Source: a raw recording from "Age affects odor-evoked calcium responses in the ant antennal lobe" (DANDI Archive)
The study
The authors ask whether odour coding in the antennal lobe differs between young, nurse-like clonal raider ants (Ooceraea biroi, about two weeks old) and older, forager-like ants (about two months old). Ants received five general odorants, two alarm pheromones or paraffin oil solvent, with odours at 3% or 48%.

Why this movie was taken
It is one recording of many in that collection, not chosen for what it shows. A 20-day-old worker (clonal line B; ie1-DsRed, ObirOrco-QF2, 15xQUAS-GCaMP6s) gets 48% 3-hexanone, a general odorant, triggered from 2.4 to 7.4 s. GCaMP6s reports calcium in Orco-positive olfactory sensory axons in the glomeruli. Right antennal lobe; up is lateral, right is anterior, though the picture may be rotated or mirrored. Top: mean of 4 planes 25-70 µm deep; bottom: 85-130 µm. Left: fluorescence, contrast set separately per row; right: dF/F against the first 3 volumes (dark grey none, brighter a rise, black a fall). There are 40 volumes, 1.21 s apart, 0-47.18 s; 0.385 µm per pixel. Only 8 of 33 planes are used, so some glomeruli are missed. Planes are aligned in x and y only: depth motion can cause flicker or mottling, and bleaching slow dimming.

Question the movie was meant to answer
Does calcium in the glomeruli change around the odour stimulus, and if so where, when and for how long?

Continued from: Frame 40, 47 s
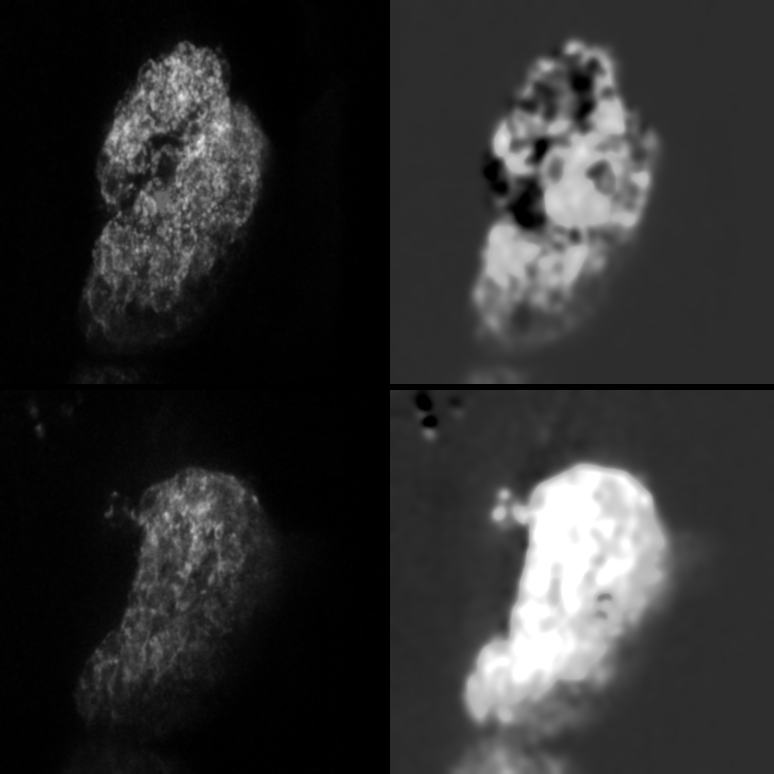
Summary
Odorant receptors paired with Orco depolarise antennal neurons, whose spikes admit calcium into axon terminals in the glomeruli; GCaMP6s reports that presynaptic step only. At rest (0 s) the terminals showed no organised activity. After the 2.4 s trigger, a few deep glomeruli rose faintly by 3.6 s, and most of the deep lobe by 4.8 s. The superficial lobe followed: its medial end was clear by 6 s, anterior and lateral glomeruli by 8-12 s. Half of the rise was reached at about 8 s in the deep lobe and 10 s in the superficial lobe. Both peaked near 17 s, well after odour offset at 7.4 s, at more than nine and nearly three times resting raw fluorescence. Both then fell together from about 19-20 s, losing a third of the rise by 30 s and half by 36-39 s, with about 30% left at 47 s. Deep dF/F was clipped, so its decline appeared late there, but raw fluorescence shows it. Lateral, anteromedial and medial-end terminals recovered fastest, posterior-medial ones slowly. Lingering 3-hexanone, prolonged receptor activation or slow calcium clearance could sustain this. Fine texture shows depth shifts at 18 and 28 s, partly reversed later.

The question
Yes: calcium in the sensory terminals rises after odour onset, in most of the deep lobe and much of the superficial lobe. It starts one to two volumes after the trigger and lasts at least 40 s. The 0 and 8 s frames show the onset, 18 s the plateau, and 30 and 47 s the partial recovery. The movie answers whether and when clearly at the level of whole layers, but individual glomeruli only partly, because deep dF/F is clipped, four planes are averaged, depth shifts, and recording ends before baseline returns. The size does not repeat: in another 3-hexanone recording of this ant, the deep rise was about a fifth as large and back near baseline by 47 s, and the superficial layer rose only about 6%. Isopropanol in this ant also drove mainly the deep lobe. Without a solvent trial, mechanical or solvent effects cannot be excluded. One ant cannot address age.

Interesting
1. The response far outlasts the odour command. Residual odour, slowly adapting receptors or slow calcium clearance could explain it. I am confident of the persistence, not the cause, and it is shorter in the other recordings of this ant. In Drosophila, calcium in most Orco-axon glomeruli is back to baseline within 20 s of sharply ended, dilute pulses (PMC5960692). Measure odour with a photoionisation detector on every trial, record antennal spikes, and compare 3% and solvent trials.

2. Deep terminals respond before most superficial ones, perhaps because more sensitive receptors project deeply. The order holds in raw fluorescence and when each layer is scaled to its own peak, although low deep baseline exaggerates the percentage. The ring-shaped deep glomerulus that rose first was among the first to recover, so early recruitment does not mean lasting activity; depth drift makes me moderately sure of this. Test onset thresholds and decay with a concentration series and faster, unclipped imaging of all planes.

3. The posterior compact glomerulus, bright at rest, stays flat through 12 s while its neighbours rise. Its receptor may be tuned to other odours, or high resting calcium may leave little room for a rise. I am moderately sure of the early difference, but not of the later one, because of the depth shifts. The anterior compact glomerulus looks weak only in dF/F: its absolute gain matches its neighbours', so its bright baseline may explain the difference. Test both with the other odours, including the alarm pheromones, in single depth-corrected planes, and compare resting GCaMP with a calcium-insensitive label.

